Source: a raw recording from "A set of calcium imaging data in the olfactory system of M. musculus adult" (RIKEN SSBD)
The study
In vivo two-photon GCaMP imaging (Olympus FV1000) of sensory neuron cell bodies, their axon terminals in olfactory bulb glomeruli, and mitral/tufted cells in living mice. The collection compares activity during nasal airflow (natural breathing, artificial sniffing or continuous flow) and during odors at several dilutions.

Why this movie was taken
It is one recording of that series, labelled benzaldehyde 1:100000 with continuous airflow in place of sniff pulses (both inferred from file labels; the odor itself may be pulsed). It shows olfactory bulb mitral/tufted cells, inferred to be dendrites in glomeruli; the GCaMP variant is not recorded. Both panels show the same 509 x 24 µm strip, 0.66 µm per pixel, enlarged 3x. Top: gray fluorescence, fixed contrast, lightly smoothed. Bottom: dF/F against the mean of 41-46 s, 4 µm blur, offset not subtracted: black no change, red to yellow to white increase, blue to cyan decrease. 188 frames, 0.106 s apart, each the mean of 3 scans, cover 41.0-60.8 s of a 315 s recording. Stimulus times are not recorded; the first of six presentations is inferred at about 48 s from other sampled trials. No motion or bleaching correction.

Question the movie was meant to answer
Does mitral/tufted fluorescence change around the inferred odor time under continuous airflow, and if so when, where and in which direction?

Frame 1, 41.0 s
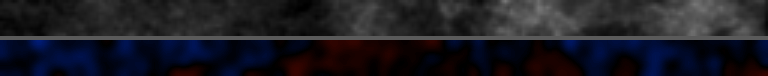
The mitral and tufted cells, the olfactory bulb's output neurons, are probably seen here through the dendritic tufts they spread inside glomeruli. In the mouse bulb, each glomerulus gathers axons from sensory neurons carrying one odorant receptor. Those axons release glutamate onto the tufts, while periglomerular and granule cells return GABA, so an odor can excite some output cells and suppress others. Dendritic depolarization and spikes let calcium in, and GCaMP reports it with a lag of tenths of a second or more. Other work shows that many sensory neurons also respond to airflow pressure, so sniffing normally imposes a rhythm on the bulb. Continuous flow should remove much of that rhythm, and the experiment asks how dilute benzaldehyde then shifts output activity.

For now the network appears to be at rest or in ongoing spontaneous activity, about 7 s before the inferred odor. GCaMP signal is concentrated in two diffuse patches roughly 100 µm apart, a spacing that suits neighboring glomeruli, with dimmer neuropil between and beside them. Brightness here mixes expression, depth and resting calcium, so it does not rank activity. Departures from baseline are weak and of both signs, and a single frame cannot separate spontaneous calcium fluctuation from noise or slight brain motion.

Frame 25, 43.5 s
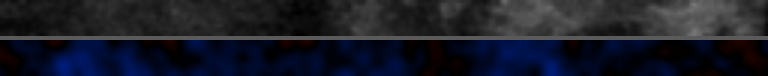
The output neurons show no sustained change in calcium over these 2.5 s, so this still reads as the pre-odor state. Both bright glomerulus-like patches keep their place and approximate brightness. Each carries weak flickers, below 10% of baseline, that reverse within about half a second. The slight decrease now spread over much of the strip follows a patchy increase moments earlier, so it is not evidence of inhibition.

These flickers already respect glomerulus-like territories. GCaMP falls in the inner patch near 41.5 s while the outer one stays level, rises across the outer patch near 42.2 s, then rises in the inner patch near 43.0 s as the outer one dips. Photon noise would not lift a territory some 50 µm wide together and leave its neighbor out. Weak spontaneous or residual breathing-linked bursts, shared by tufts on one glomerulus's input, would, although slight uneven brain movement in depth could also brighten regions separately. This interval also lies inside the baseline window, so it mainly sets the flicker that any odor response must exceed and outlast.

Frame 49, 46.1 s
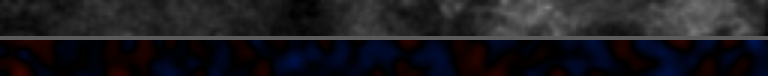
The mitral and tufted cells still show no lasting calcium change, and by 46.1 s the strip is back near baseline. Their flicker continues territory by territory. At 44.0 s a brief GCaMP increase largely fills the inner of the two bright patches, and by 44.4 s it has gone while the dimmer neuropil at the far end of the strip rises instead. At 45.2 s the two bright patches depart in opposite directions, and at 45.3 s the inner one reaches about 14% above baseline, the largest rise so far.

Such regional independence would suit tufts sharing one glomerulus's sensory input and local inhibition, firing brief spontaneous or residual breathing-linked bursts. These changes vanish within about half a second, which is fast but possible for a small GCaMP transient. The patches keep their place, which argues against large sideways movement, but slight motion in depth could brighten regions separately. With no sustained shift before the inferred odor time, these swings remain background against which a response must be judged.

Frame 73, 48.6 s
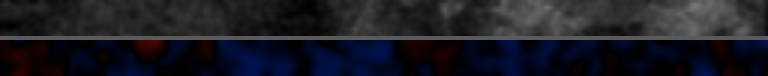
The output neurons show no sustained odor response by 48.6 s, about half a second after the inferred onset; each territory goes on flickering by itself. GCaMP rises about 13% across the inner bright patch at 46.3 s. The outer bright patch then gives two separate brief rises, about 12% at 47.0 s and 9% at 47.9 s, with a return to baseline between them and a last weak rise at 48.2 s. The inner patch stays level or rises only weakly during these, and the far neuropil makes its own 10% rise at 47.6 s between two shallow decreases.

The rises in the outer patch also take in the dimmer neuropil just inside it, so both may belong to one functional territory. Brief bursts by tufts sharing one glomerulus's input would give this pattern, though slow movement in depth remains possible. Because these rises begin before the inferred odor time and match the earlier flicker in size, they are poor evidence for benzaldehyde. The lack of response is not yet telling either: odor delivery, receptor transduction and GCaMP's rise all add delay, and the onset itself is uncertain.

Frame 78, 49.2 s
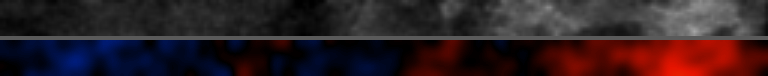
The output neurons of the outer bright glomerulus have probably begun a synchronized calcium response, about a second after the inferred odor onset. After a weak, patchy rise at 48.8 to 48.9 s that had nearly faded by 49.0 s, GCaMP jumps across almost the whole patch within one frame, by 49.2 s. The tufts visibly brighten in place, beyond the earlier background swings.

Such a rise suits benzaldehyde-driven glutamate release from sensory axons onto tufts sharing one glomerulus, with dendritic excitation probably helping to recruit them together. The increase weakens toward the inner patch, which had risen modestly by 49.0 s, perhaps through weaker input or out-of-focus light from its neighbor. The far neuropil dips slightly, but no more than before, so inhibition is not shown.

Because the jump occupies a single frame, a spontaneous burst or movement in depth remains possible; persistence over the next frames would favor an odor response.

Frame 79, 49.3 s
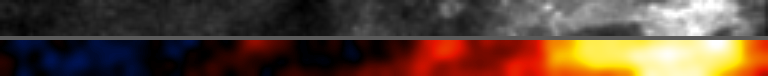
The output neurons' tufts are now in a strong, synchronized calcium rise. The previous frame's jump was the start of it, because GCaMP climbs steeply again by 49.3 s, far beyond any earlier swing. The tufts of the outer patch brighten in place and their texture stands out, so movement in depth is now a poor explanation. Sensory glutamate, probably amplified by dendritic glutamate release and electrical coupling among tufts of one glomerulus, could recruit them this fast.

The strong rise also fills the dimmer neuropil toward the inner patch and falls off near that patch's edge. The responding territory is therefore wider than resting brightness suggested, either one large glomerulus or two adjoining ones. The inner patch rises more weakly, as does a separate small spot beyond it, while the far neuropil stays near or slightly below baseline. This regional selectivity and the timing, just over a second after the inferred onset, favor benzaldehyde, though one trial cannot exclude a spontaneous burst.

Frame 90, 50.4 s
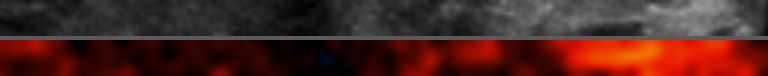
The outer glomerulus's output neurons keep their calcium raised for about a second in two waves, and both waves recruit tufts along the whole strip. GCaMP there reaches at least 150% above baseline from 49.4 to 49.6 s, partly falls to about 60% at 49.8 s, peaks again at 50.0 to 50.1 s and drops to about 30% by 50.4 s. The inner patch follows at about 78% and then 63%, and the far neuropil at about 43% and 36%. At 49.9 s the far neuropil is nearly back to baseline while the outer glomerulus is already climbing again.

The far neuropil lags the outer glomerulus by about 0.15 to 0.2 s in both waves. Other work finds onset latencies of odor responses in juxtaglomerular interneurons that spread over about 150 ms and depend on the glomerulus (PMC6397951), so this delay suits separate glomeruli driven in turn. Brain movement is a poor explanation for the far rise: it is about four times any pre-odor swing there, and its fine processes brighten in their usual pattern. The dark gap in the strip gains only about 17%, which argues against a uniform brightness change. The signal halves in about 0.2 s everywhere, within the range of fast GCaMPs, which halve in 0.14 to 0.28 s in fly neurons (PMC10060165). Two bursts of sensory drive, or one burst interrupted by granule and periglomerular inhibition, could shape the waves. Widespread benzaldehyde excitation is now the best reading, though onset time is only inferred.

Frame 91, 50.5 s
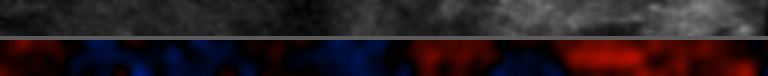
The outer glomerulus's output neurons lose most of their remaining calcium signal within one frame, closing the second wave. What is left at 50.5 s is a weak elevation, about 14% in the dimmer neuropil just inside the outer bright patch and about 8% in the patch itself. This neuropil belonged to the territory that responded at 49.3 s, so a small tail of tuft calcium probably outlasts the wave there. A weak increase also remains beyond the inner patch, near the earlier small spot, while the inner patch itself is back at baseline.

The far neuropil settles from slightly raised to baseline in the same frame. The simplest reading is that excitation ended earlier in all these territories, and calcium extrusion and GCaMP unbinding are now finishing together. Spent sensory drive or granule and periglomerular inhibition could have ended the firing, and the fluorescence cannot tell them apart. The tuft texture holds its pattern in the outer and inner patches, so lateral drift or a large depth shift is not needed to explain the fall. The shallow decreases elsewhere match pre-odor flicker and do not show suppression.

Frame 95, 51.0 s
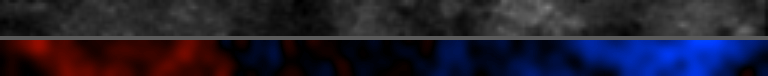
The outer glomerulus's output neurons pass from excitation to a GCaMP signal clearly below their pre-odor level. The residual tail seen at 50.5 s is brief: it shrinks to a small spot by 50.6 s and is essentially gone by 50.8 s. Meanwhile the decrease spreads and deepens over the outer patch and much of the adjoining neuropil, roughly the territory that had responded most strongly, reaching about 18% at 51.0 s. Pre-odor dips here never passed 7%.

Post-excitatory suppression is plausible. Periglomerular and granule cell GABA, with the output neurons' own afterhyperpolarization, could silence spontaneous firing and let resting calcium fall. Sensory axons could also release less glutamate after the odor; in other work, suppressed mitral and tufted calcium was nearly always matched by a fall in glutamate input (PMC8059884). Either route requires some tonic drive beforehand, which continuous airflow could supply.

The outer tufts' fine structure fades more than the diffuse glow around it, as if the most active processes dim most, while the inner patch keeps both its brightness and its texture. Bleaching or a movement of the whole tissue therefore fits poorly, but a depth shift confined to the outer end remains possible. The far neuropil, slightly low until 50.8 s, jumps about 8% above baseline at 51.0 s, within its usual flicker.

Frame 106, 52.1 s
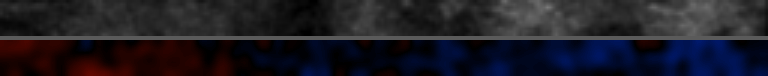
The outer glomerulus's output neurons are slowly recovering from their calcium dip. It stays deep at 51.2 s and then shrinks over about 0.9 s, leaving a weak, patchy decrease of about 6% by 52.1 s. That gradual return suits waning suppression: periglomerular and granule cell GABA and afterhyperpolarization fade, or sensory glutamate release recovers, so tonic firing and resting calcium can rebuild. A slow return of the tissue to its earlier depth could look similar, but the inner patch keeps its usual texture throughout.

The far neuropil follows a different course. Its increase at 51.0 s is mostly gone by 51.2 s, turns into a shallow decrease by 51.6 to 51.9 s, and returns about 4% above baseline at 52.1 s. These small swings are the size of its pre-odor flicker, roughly a tenth of its rises in the two response waves, so they give no ground for a common breathing rhythm. While the outer glomerulus recovers, the far neuropil falls, so the dip is regional rather than shared. Suppression is now more plausible, though still not proven.

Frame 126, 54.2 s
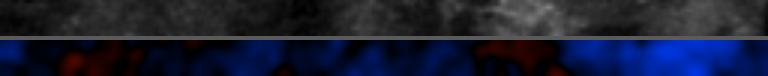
The outer glomerulus's output neurons come close to recovering and then dip again, without a second strong excitation. Their weak decrease persists through 52.9 s and is nearly gone by 53.2 s. After a further dip at 53.4 to 53.5 s, deepest in the outer patch and shallow elsewhere, they are back at baseline at 53.9 s. By 54.2 s GCaMP falls about 17% below it across the outer patch and, less deeply, the neuropil just inside it. The inner patch stays at or just above baseline, so the drop is regional.

A new bout of granule or periglomerular inhibition, or a lapse in tonic sensory drive, could lower resting calcium. The speed is no objection, because this patch lost a far larger share of its signal over a similar time when its odor-time response ended. The tufts also lose contrast as they dim. That would follow if their most active processes fell silent, but uneven movement in depth would look the same. The far neuropil, raised at 52.1 and 52.9 s, is low by 53.5 s and still low at 53.9 s as the outer patch recovers, which could reflect separate circuits or tilt.

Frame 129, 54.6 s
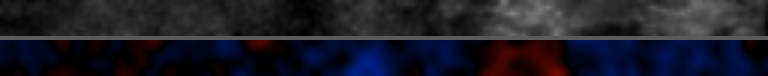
The outer glomerulus's output neurons recover quickly from their second deep dip. GCaMP stays low there through 54.3 s, begins to return by 54.4 s and is only slightly below baseline at 54.6 s, whereas the first deep dip took over a second to fade. Resumed firing after a brief bout of granule or periglomerular inhibition could restore calcium this fast, and so could a brief movement in depth. The two cannot be separated here, so this dip says little about whether the longer first one was suppression.

The inner patch, near or just below baseline at 54.3 and 54.4 s, brightens across most of its width by 54.6 s, with fairly sharp edges. A small spontaneous or residual breathing-linked burst, shared by one glomerulus's tufts, would give that shape, and similar bursts filled this patch before the odor. Its processes also sharpen in place as the outer patch brightens, so a depth shift could contribute. A rise this modest, more than 6 s after the inferred onset, is not evidence for benzaldehyde.

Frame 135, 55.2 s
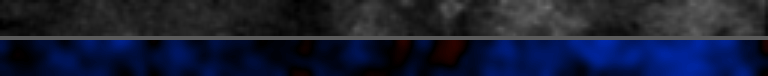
Brief calcium rises appear in the inner glomerulus-like patch and the far neuropil, with no new excitation of the outer glomerulus. The inner patch stays raised at 54.7 s and is at or below baseline by 54.8 s. The far neuropil starts rising at 54.7 s, peaks about 13% above baseline at 54.8 s and is back near baseline by 55.0 s.

This is not good evidence of a wave passing between them. An inner rise came before a far one at 44.0 to 44.4 s, but with a longer delay, and larger inner rises at 45.3 and 46.3 s had no far rise after them. Separate spontaneous or residual breathing-linked bursts are enough, and benzaldehyde is not needed. The far rise stops at a sharp inner border and brightens the same processes seen there at rest, as tufts of a shared territory would, although slight brain movement cannot be excluded.

The outer patch stays low and sinks to about 12% below baseline by 55.2 s, with the neuropil just inside it and the inner patch nearly as low and the far end only slightly so. That graded breadth leaves room for a shared depth or brightness change as well as stronger loss of drive in the outer glomerulus.

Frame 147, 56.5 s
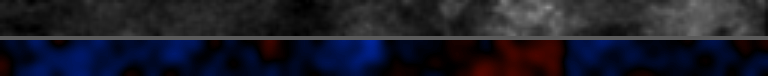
The inner glomerulus's output neurons show another brief, modest calcium rise as the outer glomerulus recovers from its latest dip. GCaMP in the inner patch stays at or below baseline through 56.2 s, then rises across most of it by 56.5 s, with a sharp border toward the outer patch. A similar territory rose at 54.6 s, so a small spontaneous or breathing-linked burst among tufts of one glomerulus is plausible. Their processes again sharpen in place, so a depth shift remains possible.

The far neuropil rises slightly at 55.3 to 55.4 s and is near baseline by 55.6 s, with no rise in the inner patch beforehand. The two territories therefore keep their own timing.

The outer patch stays low, about 14% below baseline near 55.6 s, and is almost back by 56.5 s. Weak decreases cover nearly the whole strip at 55.8 s, so a shared change, such as slight movement in depth, contributes for a moment. Bleaching fits poorly, because the other territories keep returning to baseline while the outer one has spent nearly all the time since 50.6 s below it. Lasting loss of tonic drive or renewed inhibition would explain that better, but neither is established. No second odor-like excitation appears.

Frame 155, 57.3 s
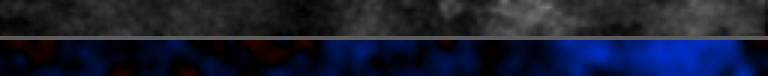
The inner glomerulus's output neurons show two modest calcium rises while the outer glomerulus falls into another dip. GCaMP in the inner patch peaks about 11% above baseline at 56.6 s, is near baseline by 56.9 s, rises again at 57.0 s and is slightly below baseline by 57.3 s. Two small bursts among tufts sharing spontaneous or residual breathing-linked input would fit this repeated territory, and each fades over about 0.3 s, much like its pre-odor flickers.

The outer patch dips at 56.8 s, returns almost to baseline by 57.0 s and falls about 15% below it by 57.3 s. At 57.0 s processes sharpen in both patches as both brighten, and both then dim, so movement in depth may contribute to these swings. Granule or periglomerular inhibition, or weaker sensory drive, could still lower the outer glomerulus's resting calcium. Its deep dips now recur without a strong excitation just before each one, so suppression set off afresh by each burst cannot explain them. A glomerulus left unstable after its response near 49 to 50 s could, as could intermittent movement.

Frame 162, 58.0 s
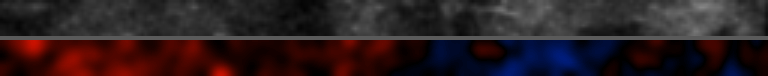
The outer glomerulus's output neurons climb out of their dip in steps while the far neuropil makes its own abrupt rise. GCaMP in the outer patch is lowest at 57.3 to 57.4 s, eases to a weak decrease by 57.8 s and reaches mixed, near-baseline values by 58.0 s. A shallow decrease covers almost the whole strip at 57.5 s, so part of this swing is probably shared depth movement rather than local granule or periglomerular inhibition.

The far neuropil, at or slightly below baseline at 57.8 s, jumps clearly above it by 57.9 s and stays raised at 58.0 s, as does the neuropil reaching toward the inner patch. Residual breathing-linked or spontaneous input to several glomeruli could drive this. However, a fine process at the inner patch's border sharpens at the same moment while that patch stays at or slightly below baseline, so tilt or uneven depth movement fits at least as well. About 10 s after the inferred onset, the rise is poor evidence for benzaldehyde.

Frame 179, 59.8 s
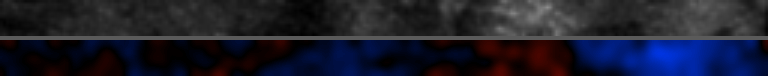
The outer glomerulus's output neurons come nearer to their pre-odor calcium level for over a second, then drop abruptly again. GCaMP there is slightly low at 58.4 s, about 5% raised at 58.7 s, briefly 8% low at 58.9 s and mixed through 59.5 s, before falling about 15% across the patch, and less in its adjoining neuropil, by 59.8 s. This is its fullest recovery since the response, as if tonic drive were returning, and it confirms that bleaching does not explain the earlier low level.

The inner patch is modestly raised at 59.8 s, with a fairly sharp border toward the falling territory, much as near 56.8 s. Inhibition between glomeruli, through short-axon and periglomerular cells, could give such opposite changes. So could tilting brain movement, since the inner processes sharpen as the outer tufts lose contrast. The two patches also flickered independently before the odor, so opposite signs need no link between them.

The far neuropil's rise is gone by 58.4 s, followed by a brief 7% rise near 58.8 s and otherwise shallow swings. No second odor-like excitation appears.

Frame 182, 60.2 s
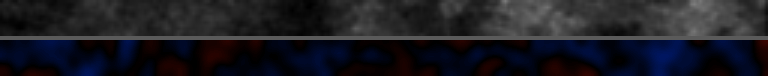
The outer glomerulus's output neurons recover from their latest dip within about 0.4 s, with no new excitation. GCaMP there is deepest at 59.8 s, eases through 60.0 and 60.1 s and is only slightly below baseline by 60.2 s, as bright points of tuft texture stand out again in place. Resumed firing after brief granule or periglomerular inhibition could restore calcium this fast, but returning contrast together with brightness fits a return to the earlier depth as well.

The inner patch loses its modest rise in a single frame, by 60.0 s, as its processes soften. A change of this size is within its ordinary flicker, so the opposite changes at 59.8 s remain weak evidence for inhibition between glomeruli. A shallow decrease then covers nearly the whole strip at 60.0 and 60.1 s before breaking into mixed values, which points to a shared component, probably brain movement. The rise from 49.2 to about 50.4 s, strongest in the outer glomerulus and weaker along the strip, remains the only candidate odor response.

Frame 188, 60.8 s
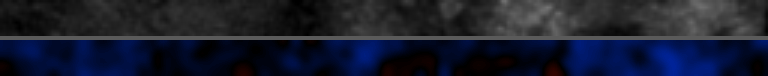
The outer glomerulus's output neurons slide into another, shallower dip, and the recording ends with no second odor-like excitation. GCaMP there is near baseline at 60.3 s, falls from 60.4 to 60.6 s across the patch and its adjoining neuropil, eases at 60.7 s and is low again at 60.8 s. The inner patch goes the other way, from slightly low to near baseline. A small region of neuropil beyond it turns from slightly raised at 60.5 s to clearly low at 60.7 s. Local granule or periglomerular inhibition could produce such independent changes, and so could uneven brain movement about 12 s after the inferred onset.

Across the movie, only the rise from 49.2 to about 50.4 s stands out as a candidate excitatory benzaldehyde response. It is strongest in the outer glomerulus and recruits the inner patch and far neuropil more weakly. Afterwards the outer territory alone stays about 8% below its pre-odor level on average, with brief deeper dips, and is partly recovered by the end. That local shift suits lasting suppression or reduced sensory drive better than bleaching, but movement in depth is not excluded. Repetition across presentations with recorded odor times would be needed to confirm either.

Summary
Mitral and tufted cells receive glutamate from olfactory sensory axons in glomeruli, while periglomerular and granule cells restrain them with GABA. GCaMP reports the resulting calcium with a lag. From 41.0 to about 49.0 s, the output neurons, probably seen as dendritic tufts, showed only brief flickers below about 15%, each filling one glomerulus-like territory largely independently of its neighbors. Tufts of the outer territory then rose together at 49.2 s and strongly by 49.3 s. Within 0.3 s the response spread along the whole strip, peaking at 150% or more in the outer glomerulus, about 78% in the inner patch and 43% in the far neuropil. A second wave peaked near 50.1 s, and excitation was over by about 50.6 s. The outer territory then fell about 18% below baseline, recovered over 1 to 2 s, and stayed about 8% low on average, with further deep dips near 54.2, 55.6, 57.3 and 59.8 s. The other territories stayed close to baseline. No second strong excitation appeared. Tuft contrast fell with several dips, which active processes falling silent or local movement in depth could both cause.

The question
The movie answers partly. Fluorescence clearly changes: a large increase begins at 49.2 s, about 1.2 s after the inferred odor onset, and lasts to about 50.5 s. It is strongest in the outer glomerulus and its adjoining neuropil, and weaker and slightly later along the rest of the strip. Its size, ordered spread and timing favor excitation by benzaldehyde, and the unchanged fine structure of the outer, inner and far regions argues against movement as its cause. A lasting decrease follows in the outer territory alone. Bleaching does not explain it, but odor-evoked suppression is not established because local depth movement remains possible. Attribution to odor is provisional: onset is inferred, only one presentation is shown, and there is no odor-free control. Without a sniff-pulse comparison, the effect of continuous flow cannot be judged.

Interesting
1. The outer territory, the patch plus the neuropil just inside it, is about 110 µm wide at 49.3 s, more than its resting brightness suggests. Other work puts the median effective diameter of mouse glomeruli near 78 µm (PMC12686850). Yet the whole territory already flickered together before the odor, which suggests one large or elongated glomerulus, though two sharing input remain possible. Confidence is moderate for the extent, low for the cause. Labelling sensory axons and imaging a depth stack would map the borders.

2. The response has two waves about 0.6 s apart despite continuous flow, and in both the far neuropil lags the outer glomerulus by 0.15 to 0.2 s. Two bursts of odor or residual breathing-linked drive reaching glomeruli at different latencies would fit; excitation interrupted by inhibition is also possible. Confidence is moderate for the waves and lag, low for the cause. Recording respiration and odor concentration at the nose would test the drive; blocking GABA receptors locally would test inhibition.

3. Deep dips appear only after the excitation and only in the territory that responded most, often while the inner patch is unchanged or slightly raised. Lasting GABA inhibition is one reading. Reduced sensory glutamate is another, since suppressed mitral and tufted calcium usually accompanies reduced glutamate input (PMC8059884). Confidence is moderate for a lasting local decrease, low for its cause. Imaging a glutamate sensor in the same tufts, with blank trials and volumetric motion correction, would separate input loss, inhibition and movement.

